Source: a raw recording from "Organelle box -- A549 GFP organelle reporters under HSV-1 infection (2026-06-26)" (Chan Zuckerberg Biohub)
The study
Live human A549 lung adenocarcinoma cells, each well carrying one GFP-tagged organelle marker, are left uninfected or given mCherry-tagged herpes simplex virus 1 (HSV-1) at MOI 3 and filmed on a spinning-disk confocal.

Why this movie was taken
It is one field of infected well B3, one of 32 infected fields (wells B3, C3) and 9 uninfected fields (well A3) filmed with this marker; it was not picked for what it shows. Top left: GFP-tagged SLC3A2, a plasma membrane marker, as a maximum projection that may not span the cells' whole depth. Top right: label-free phase, one plane. Bottom left: viral mCherry, which fills infected cells, one plane. Bottom right: Hoechst (DNA), one plane. Seven frames, 3 h apart, 0 to 18 h after virus was added; 0.352 µm per pixel. Cells can move, divide or detach unseen between frames. Fluorescence is shown at fixed contrast with gamma 0.7, the brightest parts can saturate, and bleaching, drift and focus are not corrected.

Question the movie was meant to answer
Do the plasma membrane marker, cell shape, viral mCherry signal and nuclear DNA stain change over 18 h after HSV-1 is added, and if so when and in which cells?

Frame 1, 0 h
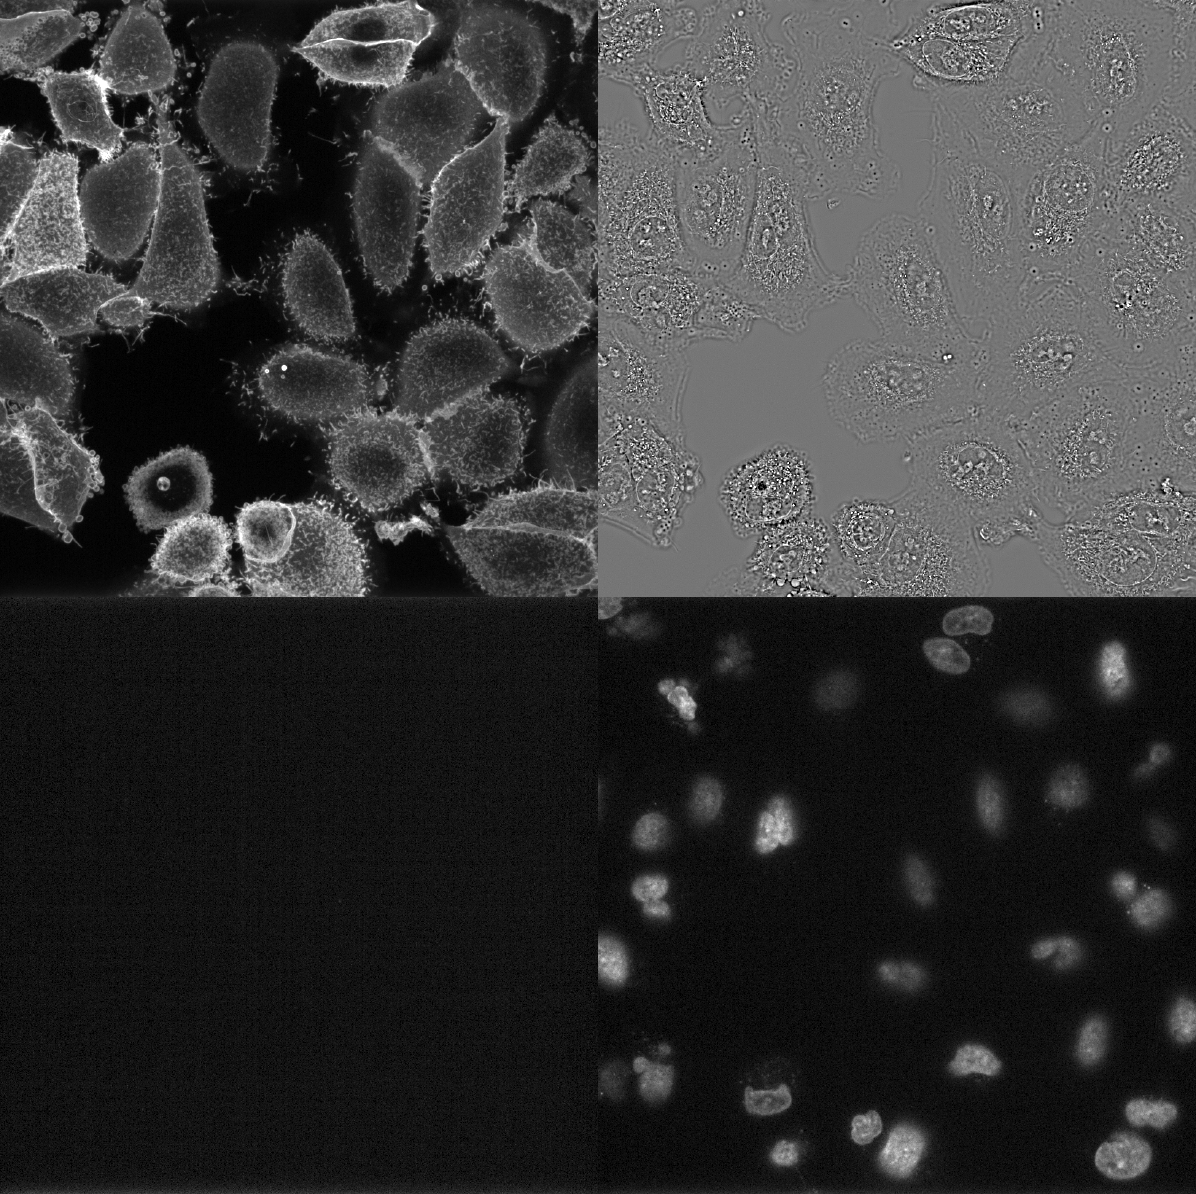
These are A549 lung adenocarcinoma cells, spread epithelial cells whose surface carries GFP-tagged SLC3A2 (CD98 heavy chain). From other work, this glycoprotein escorts amino acid transporters such as LAT1 to the plasma membrane and binds β-integrins, so it reports both membrane architecture and a nutrient-import and adhesion partner. HSV-1 fuses with or is endocytosed by such cells, sends its capsid to the nucleus, and there transcribes and replicates its DNA. The experiment asks when, and in which cells, viral expression is accompanied by changes in the surface, cell shape and chromatin.

At 0 h the cells show no detectable viral expression: mCherry is at background, as expected before new viral protein accumulates. SLC3A2 outlines fine microvilli or filopodia over the cell surfaces and is strongest where neighbours meet, probably because two membranes overlap there. Most cells are flat, with thin lamellae visible in phase, in patches separated by open substrate.

The population is already heterogeneous. Several nuclei are lobed or accompanied by small DNA bodies, and a few cells are rounded; one holds an SLC3A2-lined vesicle, probably internalised membrane, beside an indented nucleus. These features precede viral expression, so they cannot later be credited to infection by themselves.

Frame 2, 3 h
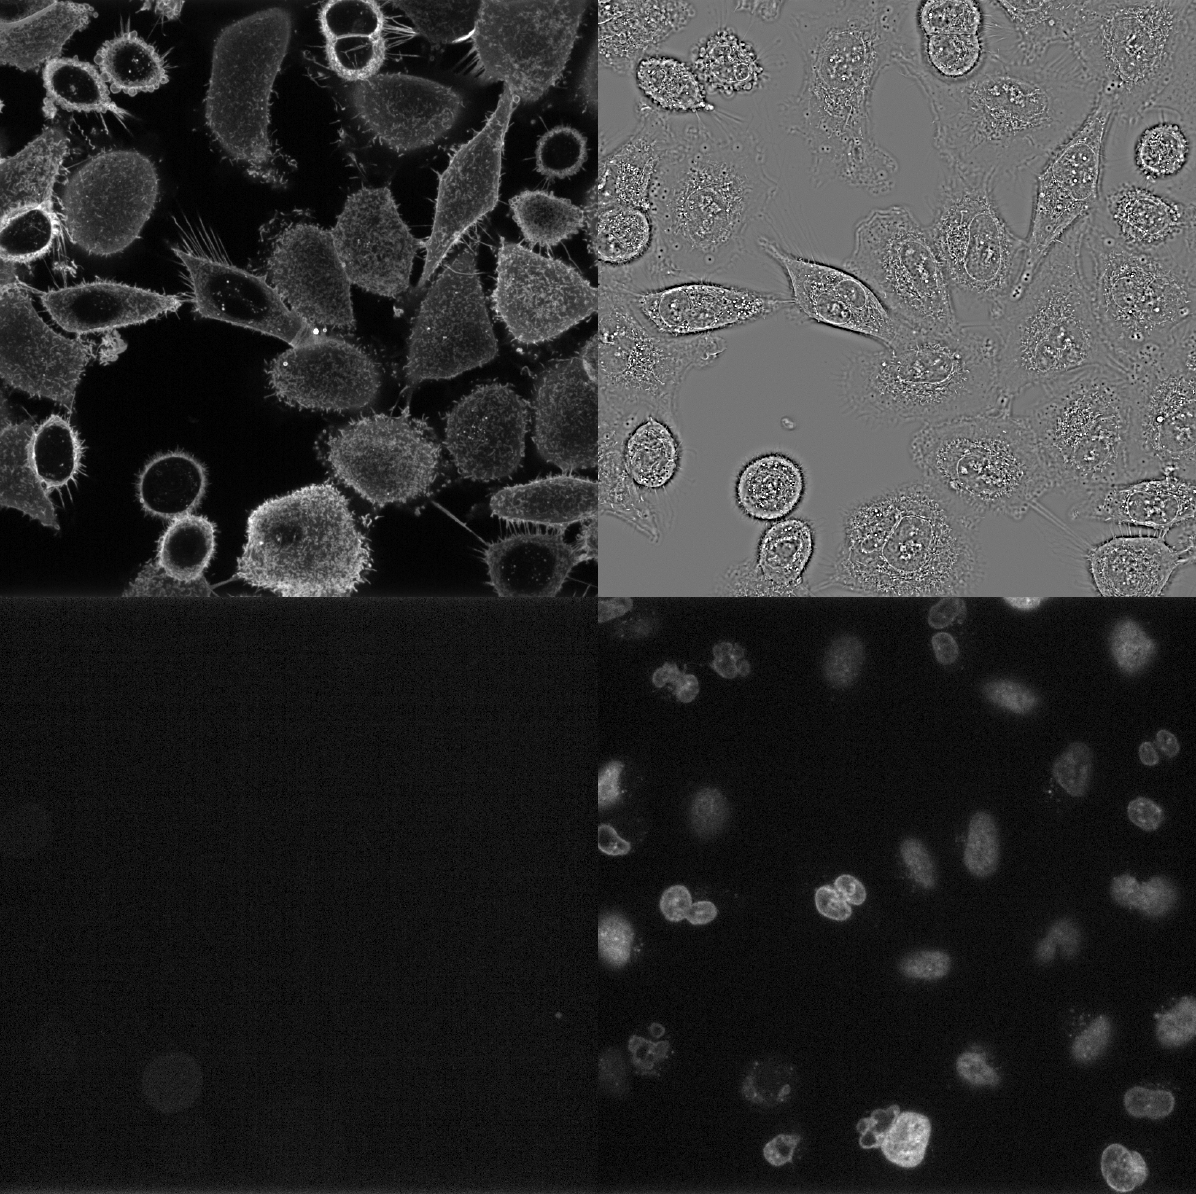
A subset of cells is pulling in its edges and letting go of neighbours and substrate, while the first viral product becomes detectable. SLC3A2-covered area falls from about 73% to 59% of the field, and several spread cells are now rounded or spindle-shaped, ringed by SLC3A2-bearing fibres. These are probably retraction fibres left where adhesions held as cortical actomyosin contracted. The dark centres need not mean lost surface protein, since a projection spanning only part of a tall cell misses its top and bottom membranes.

mCherry clearly fills one cell, which was already partly rounded at 0 h and held the SLC3A2-lined vesicle; its Hoechst is now dim and patchy, from chromatin reorganisation or a nucleus lifted out of focus. About five others are barely above background, including its round neighbour and a large flat cell that is still spread. Most rounded cells have no measurable mCherry, so rounding often precedes the reporter. Virus is the likelier cause than handling, because uninfected fields filmed the same way stay flat apart from dividing cells. Mitosis explains it poorly: most rounded cells have lobed or paired nuclei, some with bright rims, rather than condensed chromosomes.

A small round cell pressed against the large flat one has lost its separate outline, and its lobed nucleus now abuts the large nucleus beneath one SLC3A2-covered surface. Overlap, engulfment or fusion could each produce this.

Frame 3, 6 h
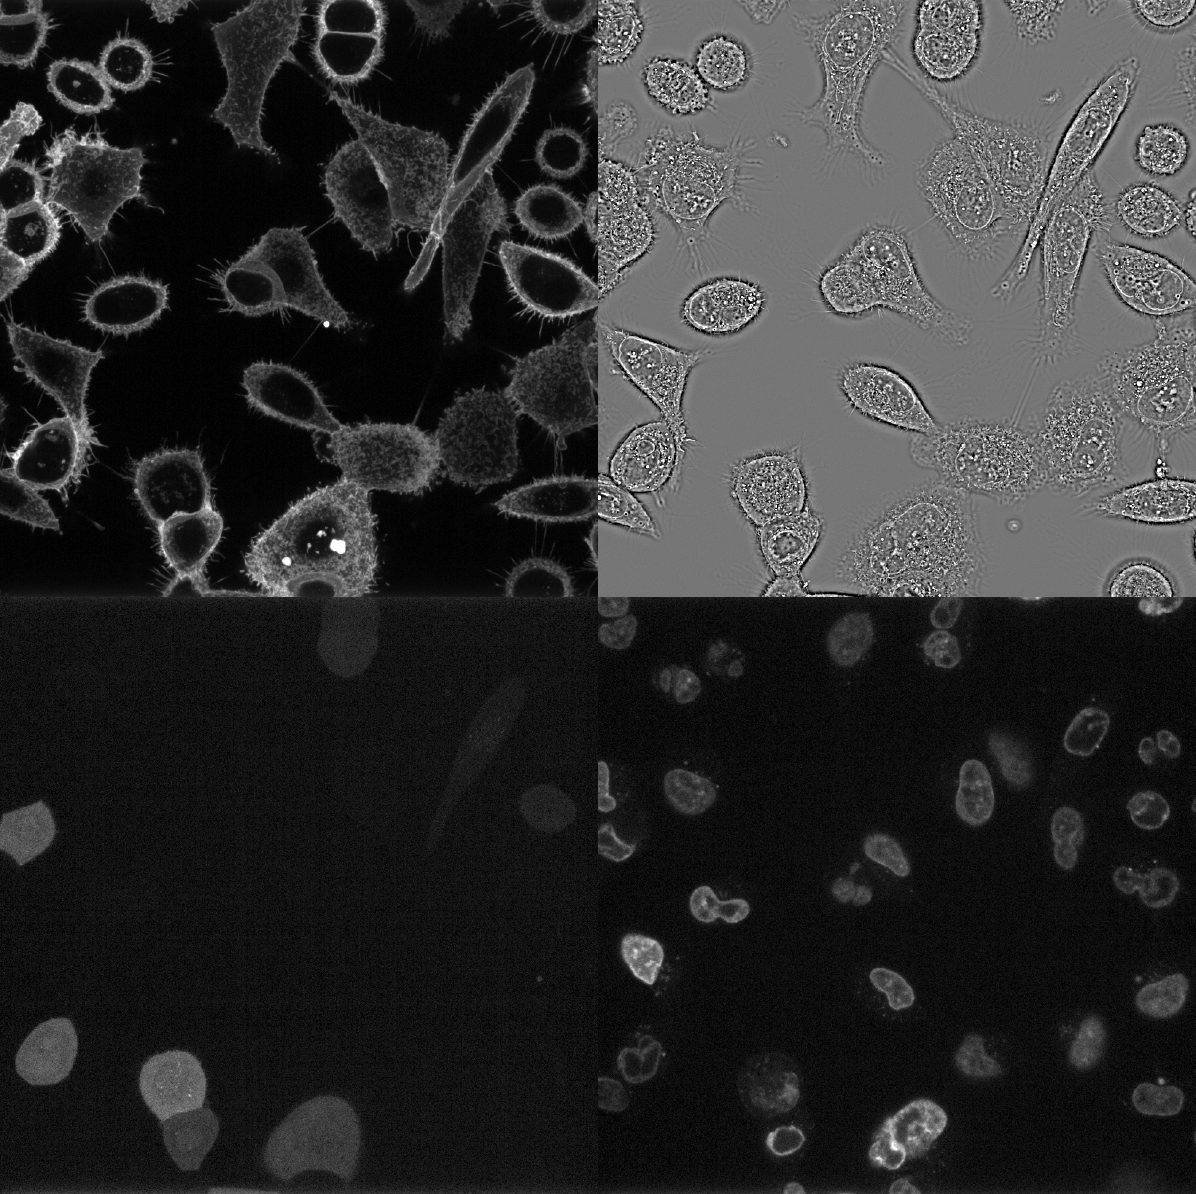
Viral expression is now accelerating but unevenly. The cells that were only just above background at 3 h have all risen well clear of it, led by the early rounded cell, and the small round cell at the right and a long spindle have newly joined them. About eight cells or touching pairs are positive. This fits asynchronous entry, genome number or onset of transcription.

Rounding and reporter remain only loosely linked. The large flat cell beside the early rounded pair expresses mCherry strongly while still spread, whereas several cells rounded at 3 h stay dark. A former spindle, still close to background, has drawn into an ovoid. Retraction is now general: SLC3A2 covers only about 39% of the field, and thin SLC3A2-bearing threads bridge the gaps, whereas cells in uninfected fields keep spreading over this interval.

SLC3A2 has appeared in bright clumps inside that large flat cell, with weaker internal patches in other mCherry-bright cells. Endocytosis or stalled secretory traffic could explain this, as could membrane from the small cell that was pressed against it. Several expressing cells, including weak ones, have nuclei with Hoechst concentrated at the rim around a dimmer interior. HSV-1 replication compartments are known to push chromatin outward as they enlarge after about 4 h in Vero cells (PMC6832731). Rims existed in some rounded dark cells at 3 h, and a thick, rounded nucleus shows its rim more easily in one plane.

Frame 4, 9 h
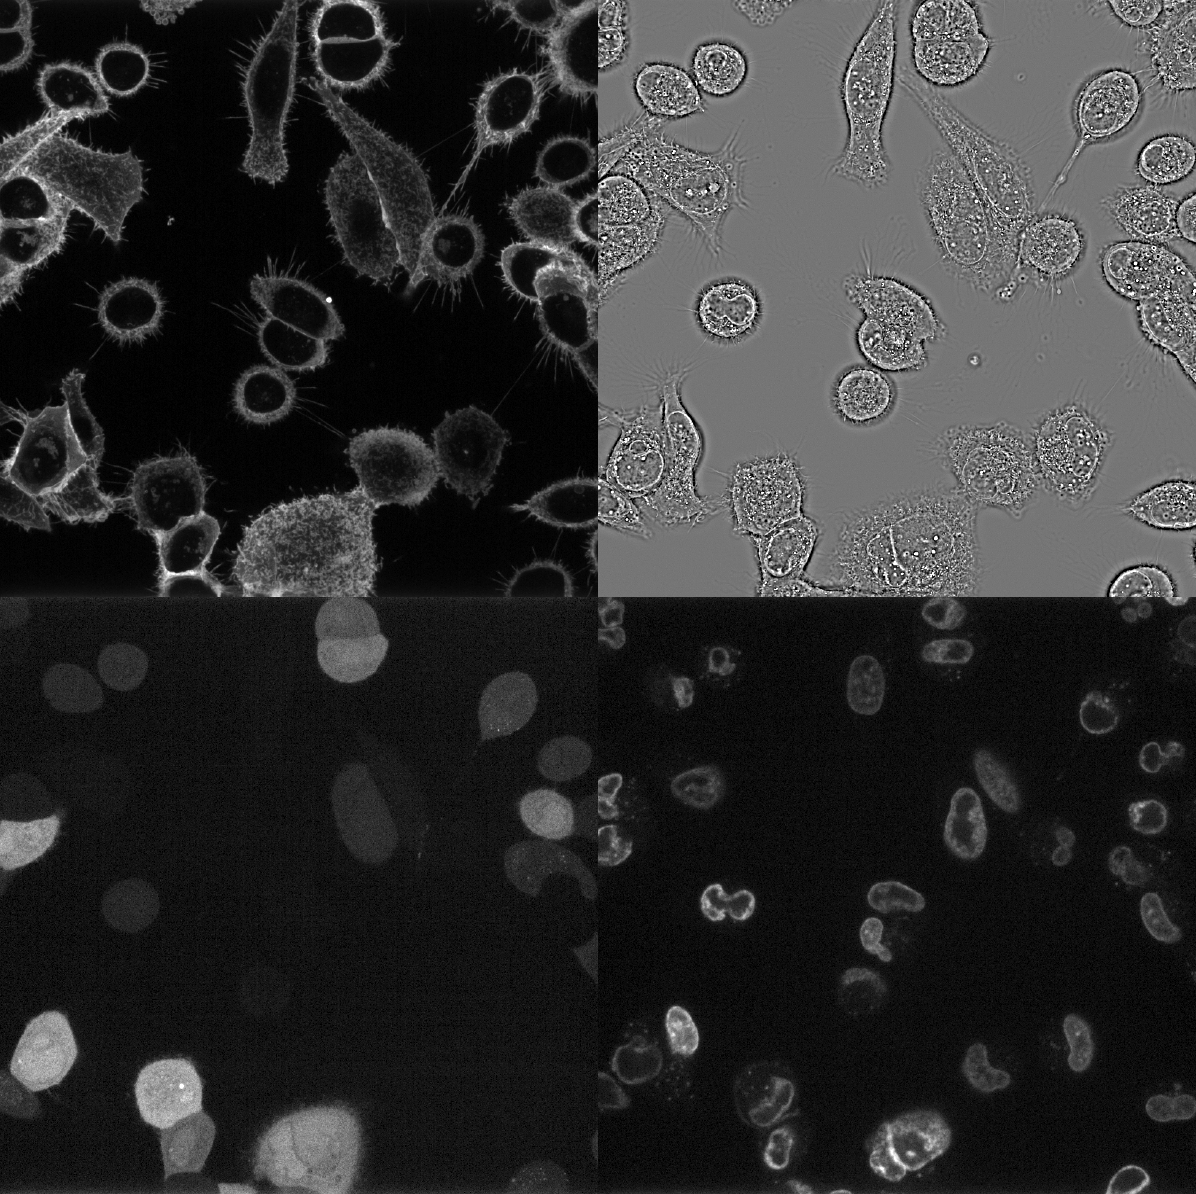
Viral expression is now spreading through the population while continuing to rise in cells that started early. The upper contacting pair and the small rounded cell at the right, faint at 6 h, are now strongly mCherry-positive. The faint spindle has also brightened, shortening into a round body with a trailing SLC3A2-bearing process, probably an adhesion that has not released.

Several cells that were rounded but dark are becoming weakly positive, including the isolated ovoid, now nearly spherical, and two upper-left cells. In these, rounding preceded detectable reporter. Uninfected cells filmed alongside do not round except to divide, so an effect of virus before the reporter is visible is likelier than imaging or handling stress. Other cells still retract without mCherry, while one flat cell expresses it weakly before rounding.

The large flat cell is much brighter, but its SLC3A2 clumps are gone and surface microvilli cover its centre. The clumps were therefore transient or have left the projected depth, not a steady build-up. mCherry fills it on both sides of its two abutting nuclei with no SLC3A2 border between them, which suits two nuclei in one cytoplasm. Weaker internal patches persist in other bright cells but also occur in a rounded one whose mCherry is barely above background. Hoechst rims are sharper in several expressing cells, including the ovoid's dumbbell nucleus, consistent with chromatin margination.

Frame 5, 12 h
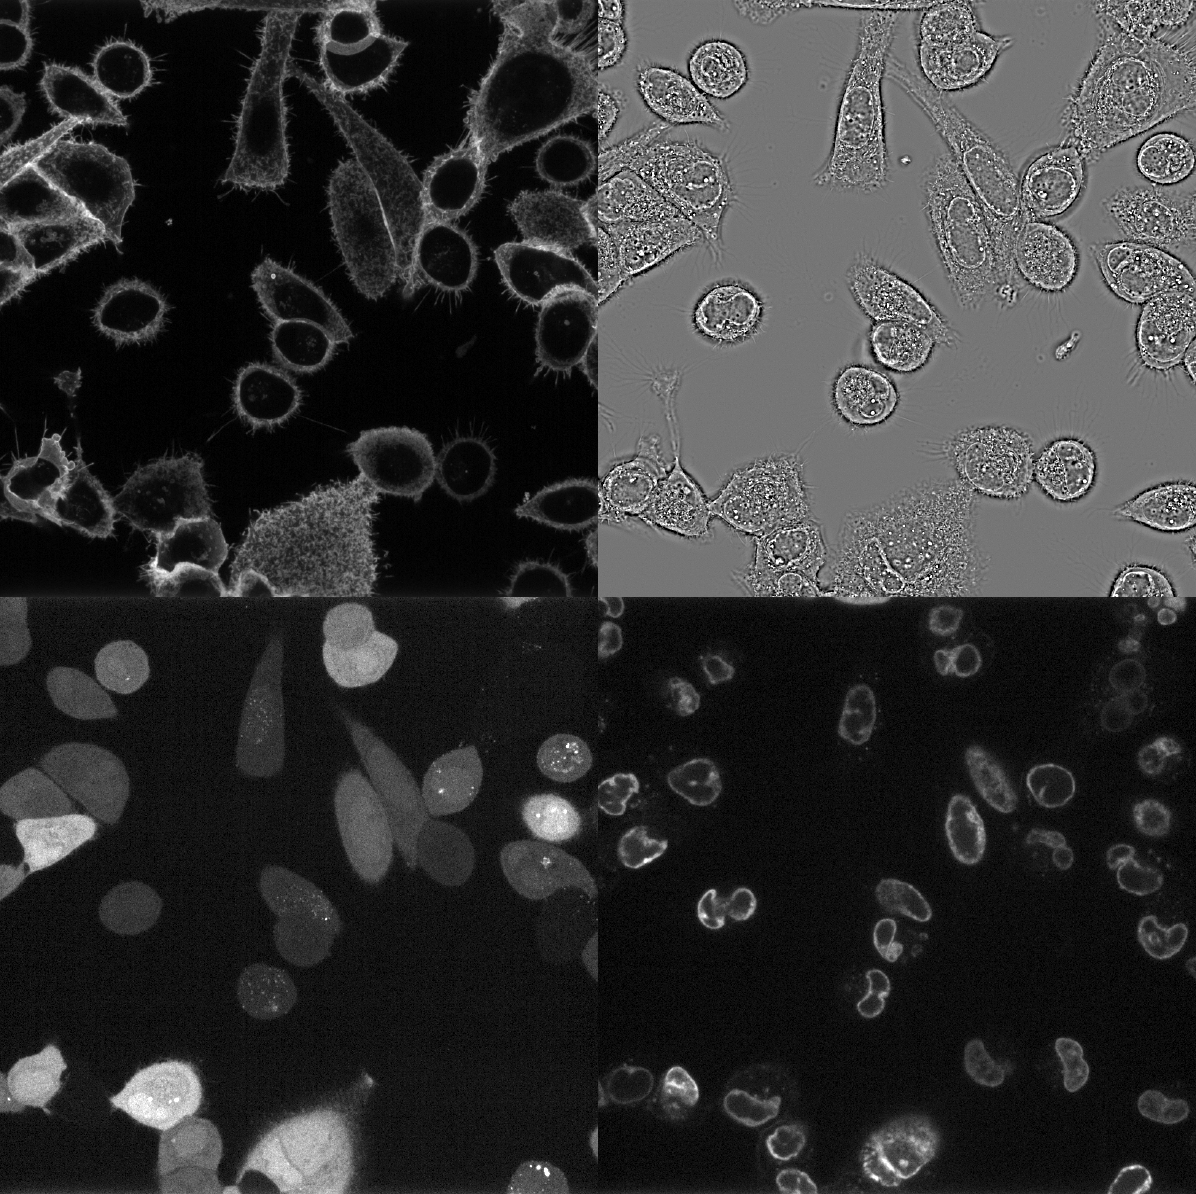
Viral expression has now reached most of the population. Cells weak at 9 h, such as the elongated contacting pair, are brighter, and the upper spindle and central pair now carry clear mCherry. This late wave could reflect slow first infections or spread between cells. Several weakly expressing cells also contain mCherry puncta, possibly endolysosomal reporter or aggregates; they cannot be called virions.

Shape remains uncoupled from expression. The spindle and elongated pair express while still extended, whereas the right-hand cell of the lower pair has rounded without detectable mCherry. The cell with the trailing process has shifted toward its neighbours as the process shortened, suggesting that the retained adhesion anchored contraction.

Surface SLC3A2 still lines even the brightest cells, but it is thinning: around round cells whose shape has hardly changed since 9 h, such as the isolated ovoid, the membrane signal is about 10-15% weaker. Internal patches persist in some cells and have faded in others, so uptake could contribute but shows no simple build-up. Hoechst rims are now clear in many expressing nuclei, whereas the dark lower pair stay more uniform. This strengthens the link to chromatin margination, although one elongated expressing cell still has diffuse DNA.

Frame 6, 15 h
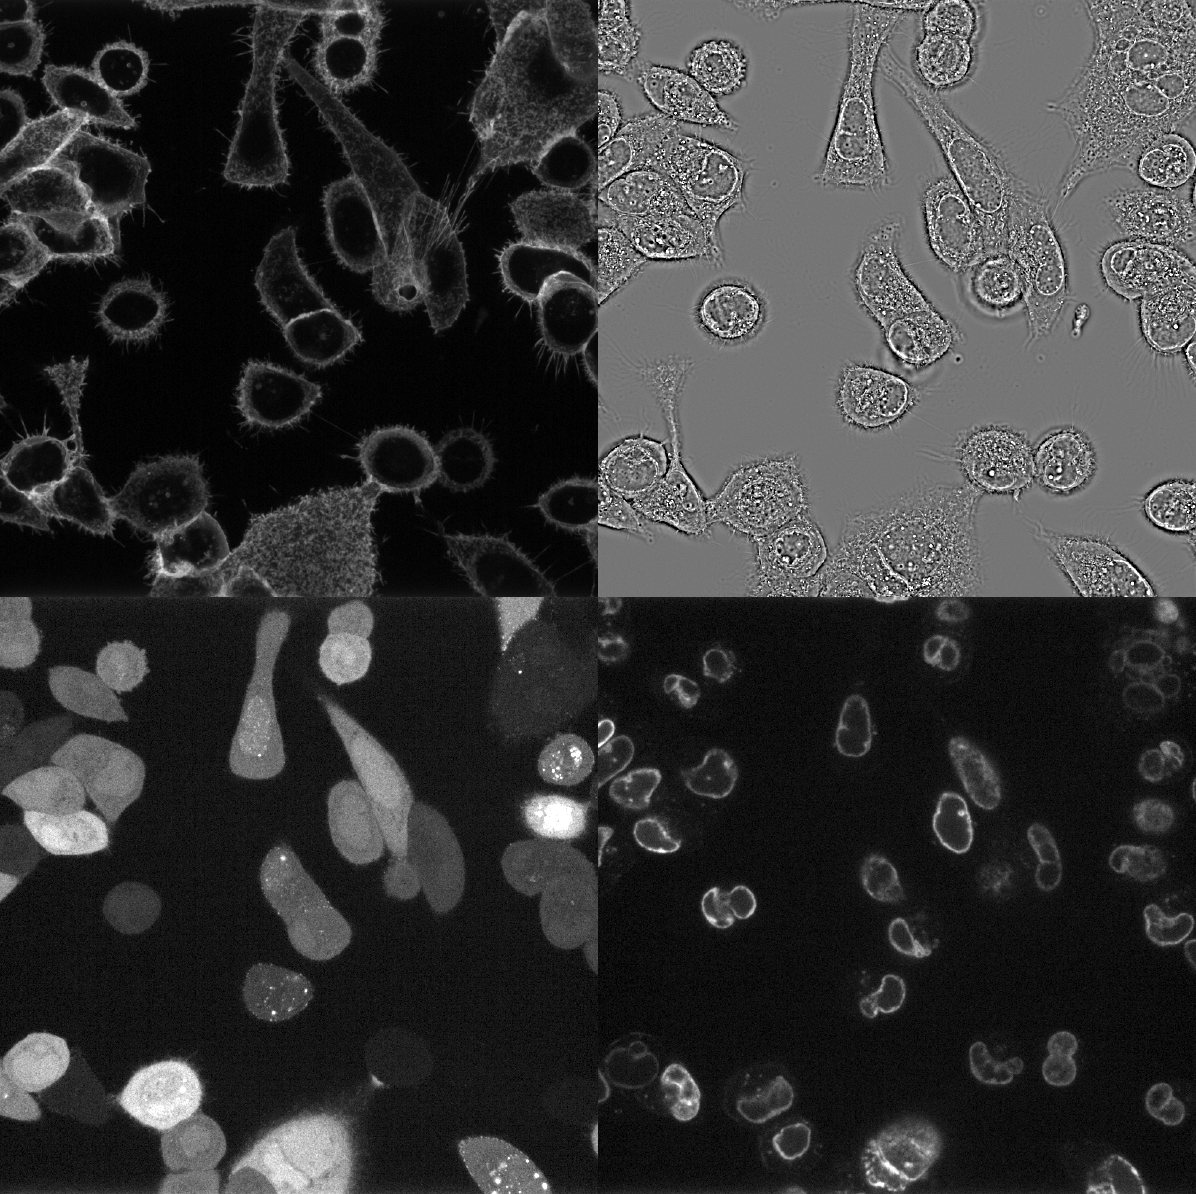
Viral expression keeps rising in late-starting cells, while cell rounding proves partly reversible. The upper spindle's mCherry has risen about fourfold since 12 h, and its nucleus has gone from a partial Hoechst rim to a sharp one while the cell stays extended, so chromatin margination, presumably around replication compartments, does not need rounding. Its elongated neighbour has brightened too but keeps diffuse DNA, so reporter level alone does not predict margination.

The large upper-right cell with many nuclear bodies has become weakly but clearly positive, and one of the dark lower pair is only now faintly so. In the isolated ovoid mCherry has barely changed.

The punctate lower ovoid has become angular and re-spread, its section enlarging from about 330 to 440 µm², and a weakly expressing rounded cell beside the elongated pair has probably extended, judging by its lobed nucleus. Some adhesion machinery therefore still works, and earlier rounding was not a one-way step toward death; in other cells the viral pUL7-pUL51 complex helps keep focal adhesions (PMC5215335).

The neighbouring punctate cell has left its place, with SLC3A2-bearing fibres nearby; it may have become the small round cell with dim, patchy DNA, whose mCherry is similar, or may have detached. SLC3A2 still lines even the brightest cells, though more weakly than at 12 h.

